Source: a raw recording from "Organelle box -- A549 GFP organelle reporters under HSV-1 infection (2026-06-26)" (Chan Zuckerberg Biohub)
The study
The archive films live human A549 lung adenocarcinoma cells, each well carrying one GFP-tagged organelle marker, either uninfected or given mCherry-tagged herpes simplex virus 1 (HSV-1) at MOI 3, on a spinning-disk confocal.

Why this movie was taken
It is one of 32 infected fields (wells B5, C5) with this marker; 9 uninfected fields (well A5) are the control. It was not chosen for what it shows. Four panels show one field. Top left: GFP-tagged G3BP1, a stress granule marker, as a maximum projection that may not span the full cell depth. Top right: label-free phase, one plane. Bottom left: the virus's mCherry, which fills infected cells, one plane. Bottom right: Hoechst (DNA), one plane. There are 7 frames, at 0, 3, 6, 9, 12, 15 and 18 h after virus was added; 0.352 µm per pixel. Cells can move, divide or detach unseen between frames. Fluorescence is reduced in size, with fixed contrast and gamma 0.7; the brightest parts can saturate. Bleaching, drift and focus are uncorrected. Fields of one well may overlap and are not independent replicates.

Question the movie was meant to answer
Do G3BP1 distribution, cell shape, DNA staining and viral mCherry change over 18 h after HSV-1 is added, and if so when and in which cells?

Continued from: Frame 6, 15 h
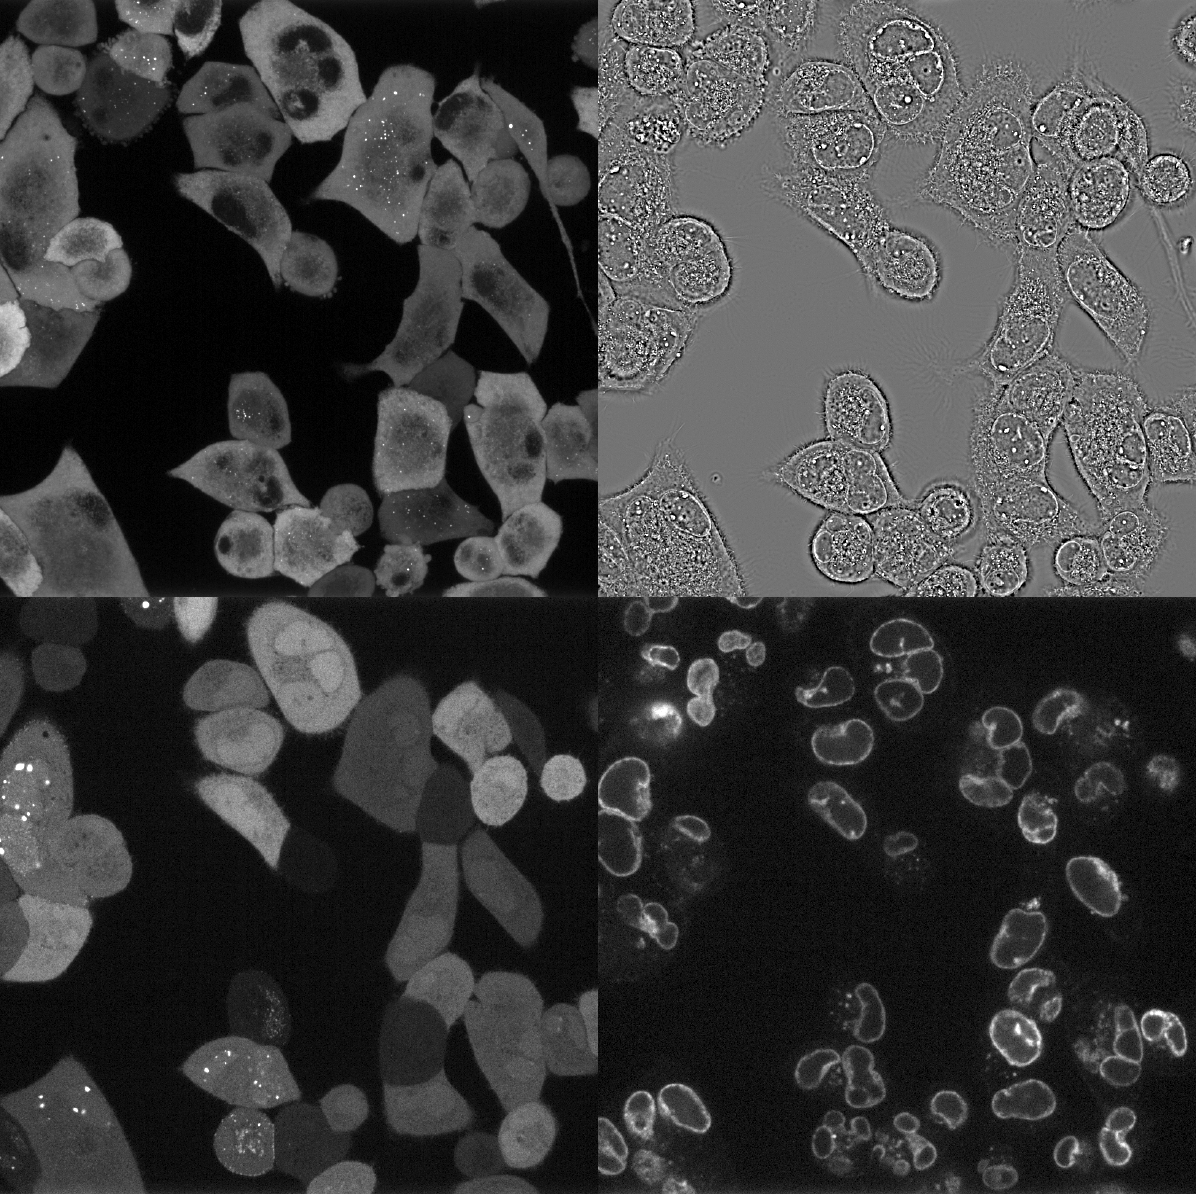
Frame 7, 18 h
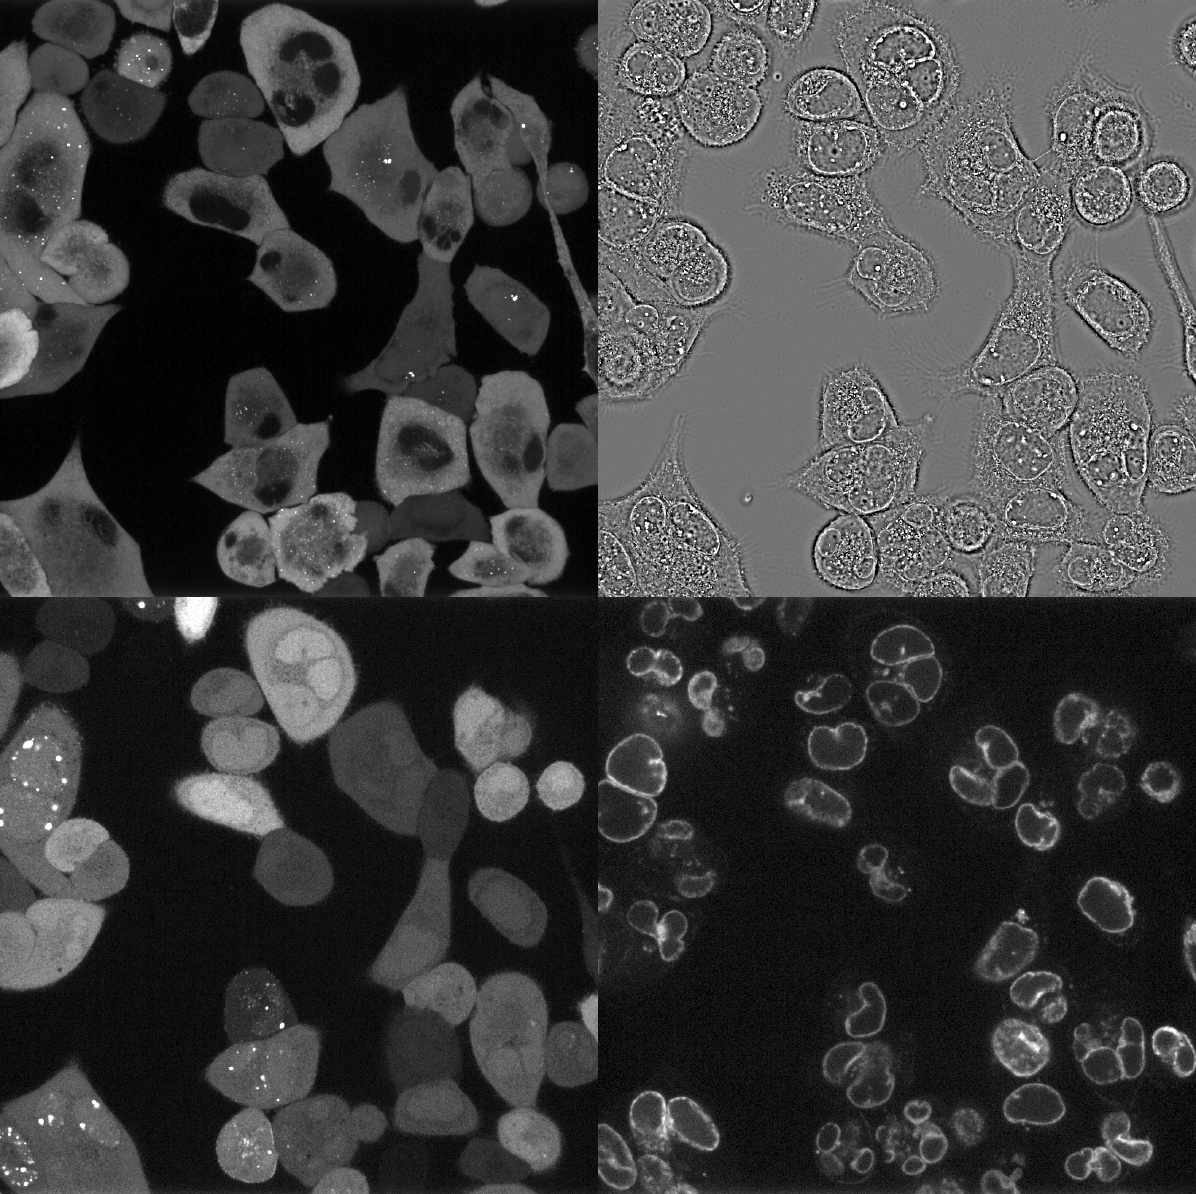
Infected cells are still raising viral expression at 18 h without wholesale lysis. The small rounded cell below the bright elongated one shows this best: it has spread, its mCherry has climbed from barely detectable, and its Hoechst now outlines lobed rims. Rounding was therefore reversible there, not a one-way step toward death. In the elongated neighbour, mCherry has brightened further and the nucleus now carries nearly twice the cytoplasmic signal, as nuclei of the multinucleate cell also exceed theirs.

G3BP1 assemblies are turning over, in both directions. The lumpy-nucleated cell in the lower cluster gained many puncta as its mCherry rose, and a positive cell at right formed a tight bright cluster while retracting. Meanwhile, the broad spread cell exchanged many small puncta for a few coarse ones, perhaps by fusion, and the dim lower cell lost most of its own. Viral suppression of granules is thus incomplete and varies between cells, although most positive cells still lack a strong granule response. Granules are not confined to infected cells: the blebbing mCherry-negative cell at upper left keeps bright puncta, while its dim, equally negative neighbour has lost nearly all of its own.

The diffuse G3BP1 signal has also sunk, to about 60% of its 0 h level across the cells, while uninfected cells lost under a tenth. Bleaching alone cannot explain that difference; viral shutoff of host expression is a likely cause.

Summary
G3BP1 condenses with mRNAs when translation stalls; HSV-1 counters the signalling behind this, and wild-type strains elsewhere do not accumulate stress granules (PMC4810271). Here, A549 cells began as a nearly confluent sheet with mostly diffuse cytoplasmic G3BP1 and no detectable mCherry (0 h). By 3 h cells were compacting, and a few mCherry-negative cells held puncta. At 6 h the sheet broke up and a handful of compact cells expressed mCherry, some with Hoechst pushed to the nuclear rim, consistent with expanding viral replication compartments. By 9 h about twenty cells were positive, and by 12–15 h most of the sheet was, with rimmed nuclei now common.

G3BP1 stayed largely diffuse in most positive cells. Puncta at 6–9 h were clearest in mCherry-negative cells, but from 12 h some positive cells gained them while others lost them, so any viral suppression is incomplete. Diffuse G3BP1 meanwhile fell to about 60% of its starting level. At 18 h mCherry was still rising, many cells remained attached, and one rounded cell had respread. Infection thus progressed unevenly, without wholesale lysis.

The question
Largely answered. All four readouts change over 18 h. Cell shape changes first, with compaction by 3 h and cell cover falling from 87% to 68% of the field by 6 h, including in mCherry-negative cells. mCherry appears in a few cells at 6 h, about twenty at 9 h and most by 15 h. Hoechst rims appear at 6 h, mainly in mCherry-positive cells at 9 h, and are widespread from 12 h. G3BP1 changes least consistently: puncta are mostly in negative cells at 6–9 h and mostly in positive cells at 15–18 h. In two uninfected fields, cells spread and divided, nuclei stayed unrimmed, mCherry stayed absent and G3BP1 lost under a tenth of its signal, so sheet breakup, rims and G3BP1 decline go with virus exposure. Puncta are less certain: uninfected cells also hold a few small specks, 3 h gaps hide events, mCherry-negative cells may be infected, and G3BP1 alone cannot prove stress granules.

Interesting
1. Chromatin remodelling and mCherry are loosely coupled. The granule-bearing cell with the bright nucleus at 9 h had rimmed and patchy chromatin at 12–15 h, yet its mCherry was still faint at 18 h, when its chromatin looked mottled again. Replication may proceed while reporter expression lags, or stall. The mismatch is clear, its cause uncertain. Test: stain ICP4, ICP8 and a late protein after live imaging.

2. mCherry specks appeared over a nucleus in the binucleate cell at 6 h, before clear cell-wide signal; bright spots later multiplied there and in other cells, mostly within the rimmed nuclei and without matching G3BP1 puncta. Other infected fields show similar spots. They could be viral assemblies or reporter aggregates in the nucleus; lysosomal mCherry is less likely. I am fairly sure they are not stress granules, unsure what they are. Test: capsid and ICP8 staining, with z-stacks.

3. A large upper cell and a smaller neighbour, separated by open space at 6 h, were joined by a broad neck with equal mCherry at 9 h and formed one outline with three nuclei at 12–18 h. mCherry in some of these nuclei came to exceed that in the cytoplasm. Fusion is the likeliest reading, though the merger itself was not filmed. Test: faster imaging with mixed cytoplasmic labels.

